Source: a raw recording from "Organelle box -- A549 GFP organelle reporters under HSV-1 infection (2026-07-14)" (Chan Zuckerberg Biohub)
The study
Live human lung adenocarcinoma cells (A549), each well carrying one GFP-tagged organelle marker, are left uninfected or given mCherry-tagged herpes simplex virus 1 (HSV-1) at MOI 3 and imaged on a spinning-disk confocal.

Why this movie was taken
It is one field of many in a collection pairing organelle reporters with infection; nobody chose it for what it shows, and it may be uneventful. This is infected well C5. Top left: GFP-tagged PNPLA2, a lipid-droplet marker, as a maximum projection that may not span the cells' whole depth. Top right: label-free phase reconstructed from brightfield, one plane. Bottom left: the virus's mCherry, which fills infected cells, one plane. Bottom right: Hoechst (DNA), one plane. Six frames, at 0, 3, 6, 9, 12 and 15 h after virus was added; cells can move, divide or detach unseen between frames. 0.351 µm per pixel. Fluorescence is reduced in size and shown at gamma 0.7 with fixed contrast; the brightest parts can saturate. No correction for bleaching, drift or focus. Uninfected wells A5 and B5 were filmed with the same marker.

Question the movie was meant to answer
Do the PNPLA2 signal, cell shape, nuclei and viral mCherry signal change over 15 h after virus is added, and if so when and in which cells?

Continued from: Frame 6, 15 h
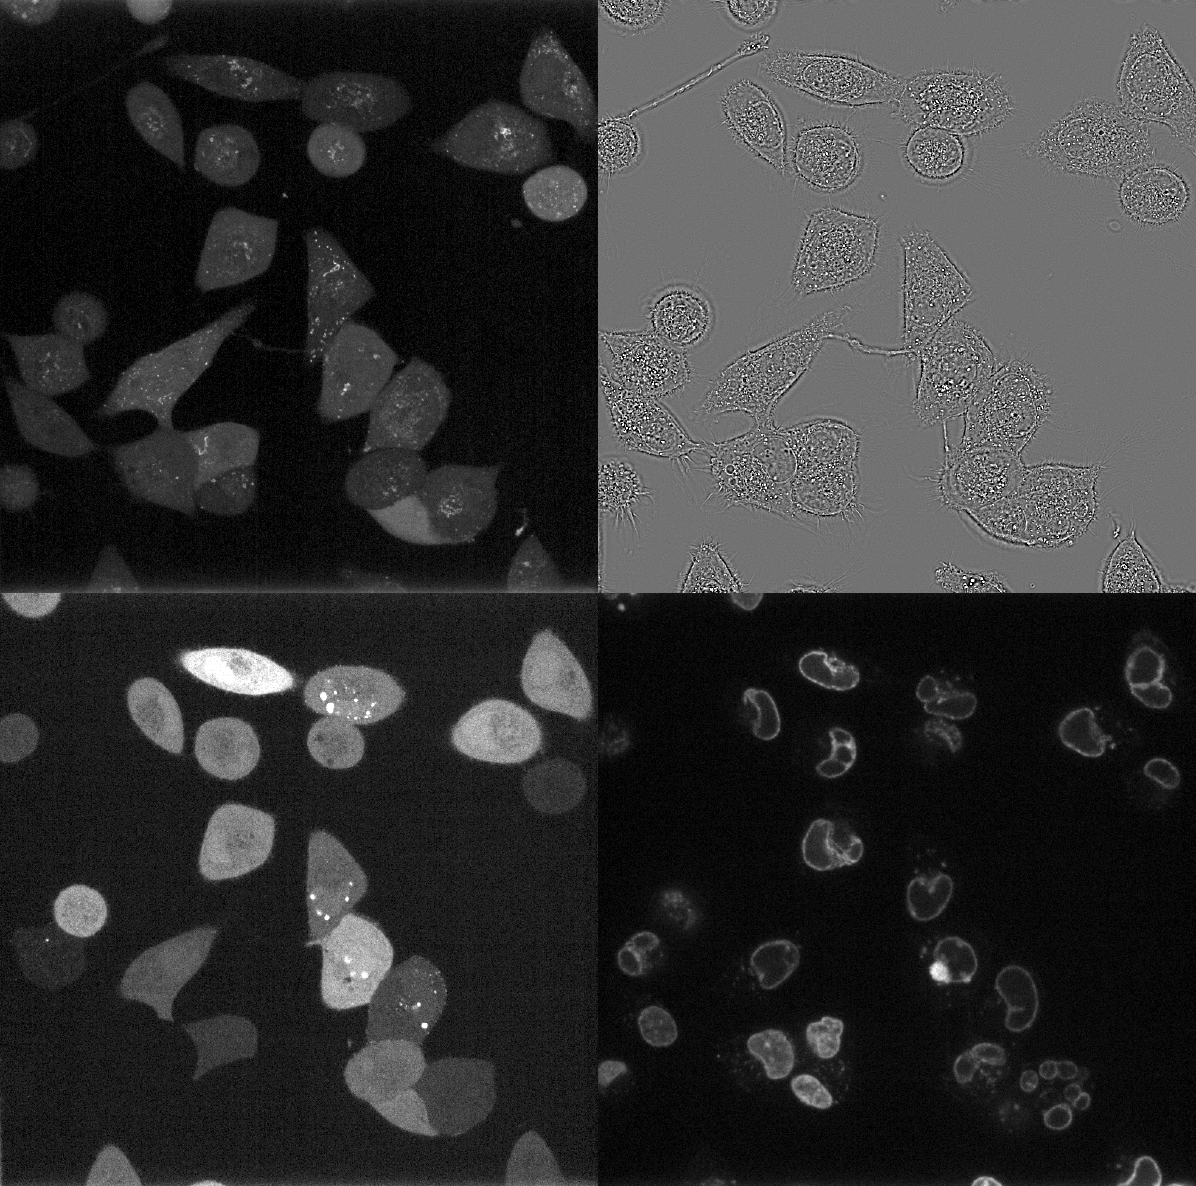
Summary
HSV-1 turns these cells' nuclei over to virus production while cell shape collapses and PNPLA2 puncta remain visible. At 0 h the cells lie flat in islands, with mostly oval nuclei and scattered puncta. By 3 h many have contracted, separated and left fibre-like fringes, and several nuclei have indented, before more than a possible trace of mCherry in one central cell. Reporter is clear at 6 h in that cell and about half a dozen others, climbs steeply by 9 h, reaches most contracted cells by 12 h and late responders by 15 h. In positive cells, Hoechst thins to rims around darker interiors, as expected if replication compartments push chromatin outward, though no viral DNA marker confirms it. From 9 h, mCherry bodies form inside some nuclei, and by 15 h larger ones sit against the rim. Shape remains flexible, and several positive cells re-spread. Part of the lower island stays mCherry-negative, and no positive cell visibly lyses. Differences in genome dose, entry time or nuclear events could explain the staggered timing.

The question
Largely answered for three of the four readouts. mCherry is absent at 0 h, at most a trace at 3 h, clear at 6 h, and rises to 15 h in most contracted cells. Shape changes by 3 h: cells here contract, as they do in a field of another infected well, whereas three uninfected fields in A5 and B5 kept spreading and dividing. Imaging alone is therefore an unlikely cause, although the effect of the inoculum itself is untested. Nuclei change too: rim-bright nuclei rise from about 6% at 0 h to about 70% at 15 h, against at most 9% at 15 h in the uninfected fields. For PNPLA2 there is no clear virus-specific effect. Punctate signal per cell area falls to about a third by 15 h, but to 34 to 45% in uninfected fields as well. Puncta near nuclei fit contraction of the cytoplasm; across the field they are no closer to nuclei than the cytoplasm is. Diffuse signal dims by about 45% here against 11 to 22% in uninfected fields, but it also dims in mCherry-negative cells, and the other infected field dims only about 15%. These are a few fields, not independent replicates.

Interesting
1. Contraction precedes detectable mCherry and can reverse as mCherry rises. The sequence is well supported and absent from the uninfected fields, so an early viral effect on adhesion is likely; which viral step is responsible is unknown. Compare UV-inactivated virus and an immediate-early reporter such as ICP4.

2. mCherry bodies arise inside nuclei, a fine scatter or a few bodies at 9 h and fewer, larger ones near the chromatin rim by 15 h. I am confident of the place and unsure of the identity: assembly sites and tag-driven aggregates both fit, since mis-tagged capsid protein VP26 is known to form capsid-trapping nuclear aggregates (PMC3432071). Identify the tagged protein, then image capsids, viral DNA and chromatin together in 3D every few minutes.

3. One cell's nucleus, oval at 0 h and bent at 3 h, is split into several lobes from 6 h, yet the cell re-spreads and is mCherry-positive from 9 h. Survival is clear. Envelope deformation or an unseen abnormal mitosis could explain the lobes, and a few uninfected nuclei are lobed too. Image every few minutes with lamin and histone reporters.

